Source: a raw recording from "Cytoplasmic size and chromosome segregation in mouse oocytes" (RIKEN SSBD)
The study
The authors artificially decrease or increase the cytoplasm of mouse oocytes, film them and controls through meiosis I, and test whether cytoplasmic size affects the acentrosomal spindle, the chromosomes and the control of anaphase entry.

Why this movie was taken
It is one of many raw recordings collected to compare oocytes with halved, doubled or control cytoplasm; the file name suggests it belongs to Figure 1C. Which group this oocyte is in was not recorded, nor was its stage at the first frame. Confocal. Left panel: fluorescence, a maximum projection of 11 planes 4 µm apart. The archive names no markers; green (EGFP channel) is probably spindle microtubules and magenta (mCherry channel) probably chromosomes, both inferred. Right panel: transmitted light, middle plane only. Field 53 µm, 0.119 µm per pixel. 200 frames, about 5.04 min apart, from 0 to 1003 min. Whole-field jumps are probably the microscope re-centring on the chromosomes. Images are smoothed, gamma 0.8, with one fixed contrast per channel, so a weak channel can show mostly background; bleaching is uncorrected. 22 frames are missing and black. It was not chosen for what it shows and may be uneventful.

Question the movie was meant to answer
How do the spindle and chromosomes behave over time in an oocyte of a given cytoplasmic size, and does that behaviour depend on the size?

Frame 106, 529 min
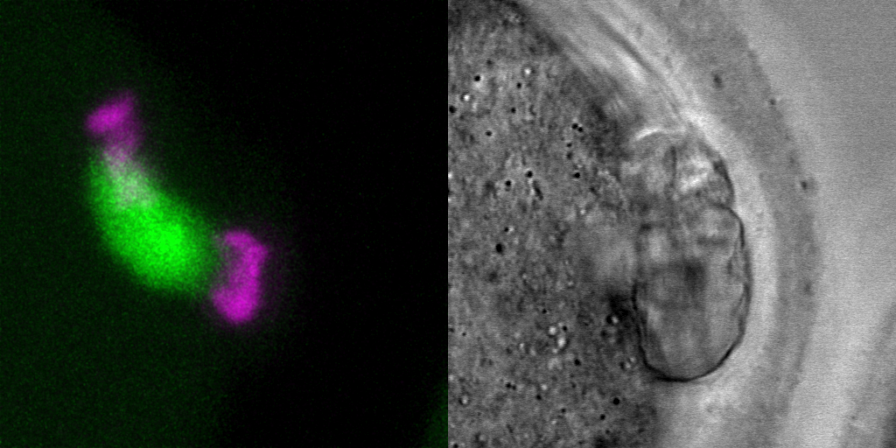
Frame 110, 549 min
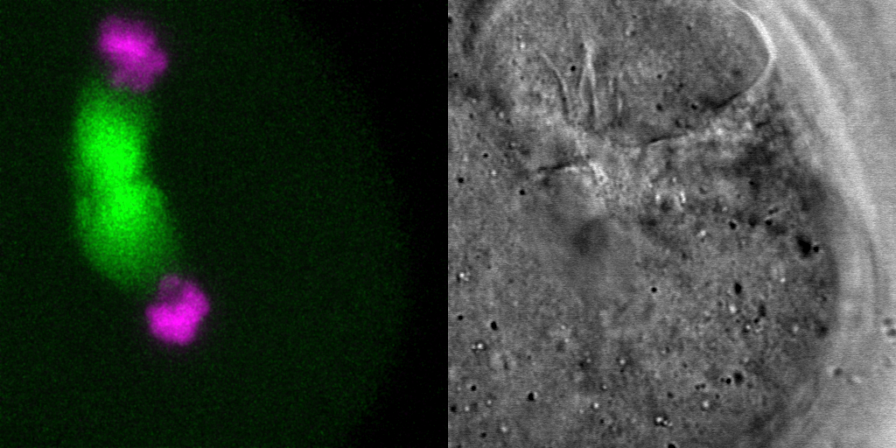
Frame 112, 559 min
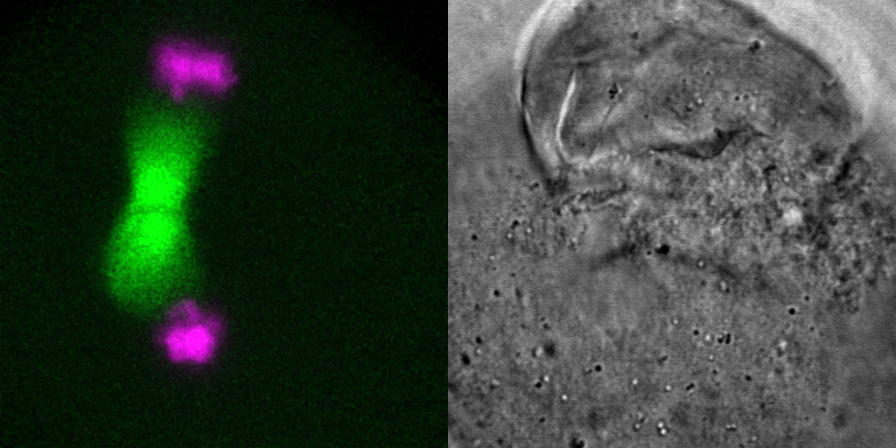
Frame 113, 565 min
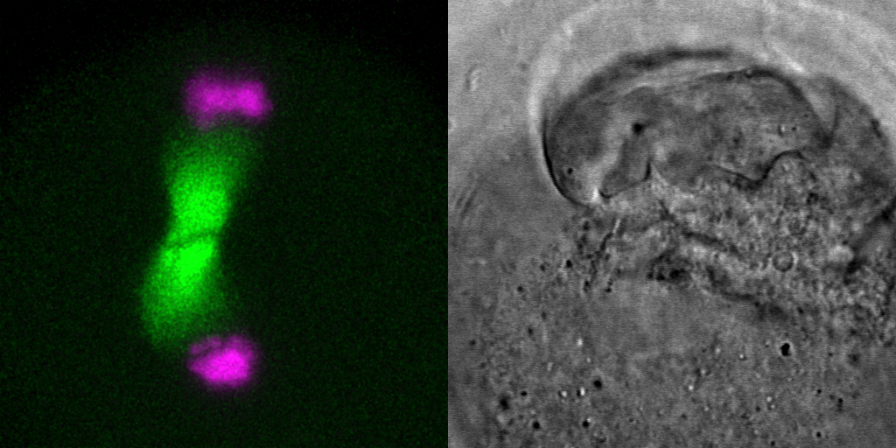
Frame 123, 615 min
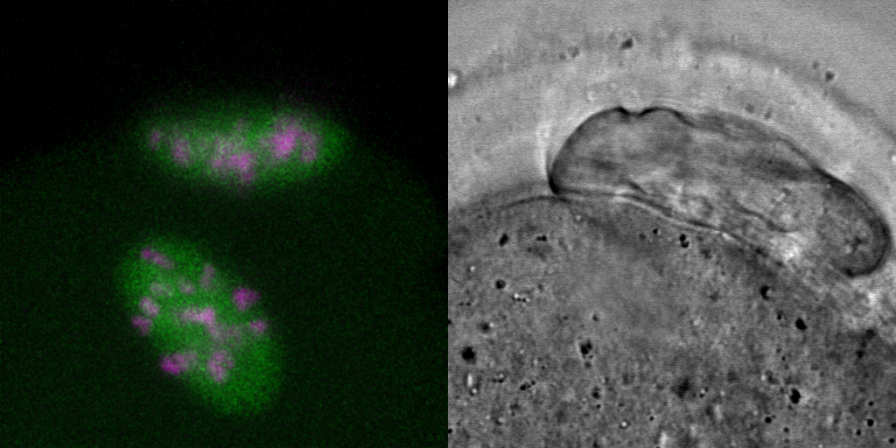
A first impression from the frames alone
The chromosome sets exchange fates: the set that first enters a protrusion is kept, the other is extruded. Seen: by 514-529 min one set lies in a lobed protrusion about 5 µm from the cell edge. By 549 min that set is deep in granular cytoplasm, the cleft around it is gone, and a second smooth lobe surrounds the opposite set and becomes the polar body by 615 min. Known: one cortex-proximal set normally enters the polar body, and spindles lying flat to the cortex can divide nearly equally (PMC6168559). Inference: both sets may have induced cortical protrusion, with the first reabsorbed after the second won. That would mean polar body choice is competitive and reversible until the furrow closes. Whole-cell rotation within the zona, or manipulation damage, are alternatives.

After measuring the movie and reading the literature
Bulged-out chromosome set taken back, other discarded
In two of four dividing mouse egg cells filmed, a chromosome set that had already bulged out of the cell was taken back in and kept, while the other set was thrown away in the polar body.

The test that matters most, measuring depth in the z-stacks, cannot be run on this projection. The claim is therefore narrow: in 2 of 4 oocytes a chromosome set visibly lodged in a protrusion at anaphase I was taken back and kept, and the other set was expelled. In the other 2 of 4 this did not happen.

Normally the pole nearest the cortex is expected to lead, bulge out and be lost. In this oocyte, set A sits in a lobed protrusion in frames 101-106. Cytosolic fluorescence just beyond A is about a fifth of the cell level in 102-105 and full beyond B. In frames 107-109 two lobes are present, one per set. Fluorescence beyond A then reaches the full level, A's cleft is gone at 110, and B's lobe is pinched off. A builds the spindle of the retained oocyte. No frame is missing, and keeping the labels fits all 21 steps better than swapping them (at most 2.8 µm against at least 11.8 µm).

In sibling L9 two sharply outlined lobes coexist, A's is lost and B is extruded, though some frames are missing and the order of the lobes is uncertain. L13 has two bulges, but the extruded set was already the nearer one. In L19 a bleb forms near one set, but no chromosomes enter it. Protrusions at both sets are thus seen in 3 of 4.

Projection could distort the order: the plate was face-on before anaphase, so B's protrusion may have begun unseen. It does not readily explain A's passage from a thin lobe to deep cytoplasm. Against a wider reading stand the two movies without recovery, the fluorescence test failing in L9, only a modest dimming beyond B in its final lobe, and unknown manipulation.

The best explanation is symmetry breaking between two protrusions with spindle rotation, inferred from meiosis II, where it is published: two protrusions, collapse of one, and a stochastic outcome biased to the nearer set (PMC8448345). A meiosis I study describes protrusion at the leading pole only and notes dispute over rotation, though it saw protrusions recede when the spindle was lost (PMC6168559). What is left as new is this sequence in meiosis I with recovery of a protruded set, within the open papers searched. The source abstract does not mention it, and the paper was not read.

Seen: identity, coexisting lobes, final fate. Untested: cause, competition, physical reabsorption, reversibility until furrow closure, dependence on size. Decisive tests: the z-stacks of frames 98-118 and of L9, then actin and myosin labelling in unmanipulated controls.

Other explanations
1. Label swap or missing frames: rejected for the main movie (21 of 21 steps favour the same labels); <0.02. In L9 residuals also reject it, despite missing frames.
2. Projection or focus: could produce the apparent order of lobes and part of the apparent disappearance, since the stage re-centres and the transmitted plane changes. It does not readily produce A's passage from a dim thin lobe (0.2 of cell level) to full cytoplasm and then to the oocyte's spindle. About 0.1 for the lobe not truly retracting; about 0.35 that B's protrusion began as early as A's, unseen.
3. Whole-cell rotation in the zona: contributes to the view turning, but cannot change which lobe holds which set; about 0.05 as the main cause.
4. Blebbing from manipulation or a weakened cortex, with the spindle entering blebs passively: not excluded; L19's chromosome-free bleb favours it as a contributor, lobes at each set in main, L9 and L13 speak against it as the whole cause; about 0.15-0.2.
5. Near-symmetric cleavage that later became asymmetric: a variant for non-perpendicular cortical spindles (PMC6168559).

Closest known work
PMC8448345 (opened), nearest: in mouse meiosis II two protrusions form over the two DNA clusters, the spindle rotates, one cluster is extruded and the protrusion over the internalised one collapses. The extruded cluster tended to be nearer the cortex beforehand (76.4% right bias), so some reversals are expected; the outcome is called stochastic. Left as new: the same sequence in meiosis I, and a set visibly lodged in a protrusion being recovered.
PMC6168559 (opened): meiosis I; protrusion described as restricted to the leading pole, two empty protrusions attributed to MII, and a dispute noted over parallel MI spindles and rotation. Non-perpendicular spindles divide asymmetrically when one pole anchors (n=13). Protrusions can recede when the spindle collapses (4 oocytes) or transiently without a spindle (3 of 16), so regression of an MI protrusion is itself known. No exchange in the passages read.
PMC3179692 (opened): MII cap protrusion and unilateral furrow rotate the spindle.
PMC7341875 (opened): one Methods hit, not relevant.
PMC2746308 (abstract only): sperm chromatin induces an ectopic protrusion.

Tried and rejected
Label swap (rejected). Projected distance as true cortical distance (rejected: plate face-on). Counting L13 and L19 as recoveries (B already nearer in L13; no chromosomes in L19's bleb). An earlier count of double protrusion in 4 of 4 was narrowed to 3 of 4. Signal beyond the sets as a protrusion test in the other movies: in L9 it did not separate A from B (0.55-3.6 beyond A, 0.5-1.9 beyond B; spindle light, weak cytosol, lobes over the cell), so it fails there and L9 rests on transmitted-light outlines; in L13 (0.86 and 0.94 at 118) it does not show both bulges. Size dependence: not testable.

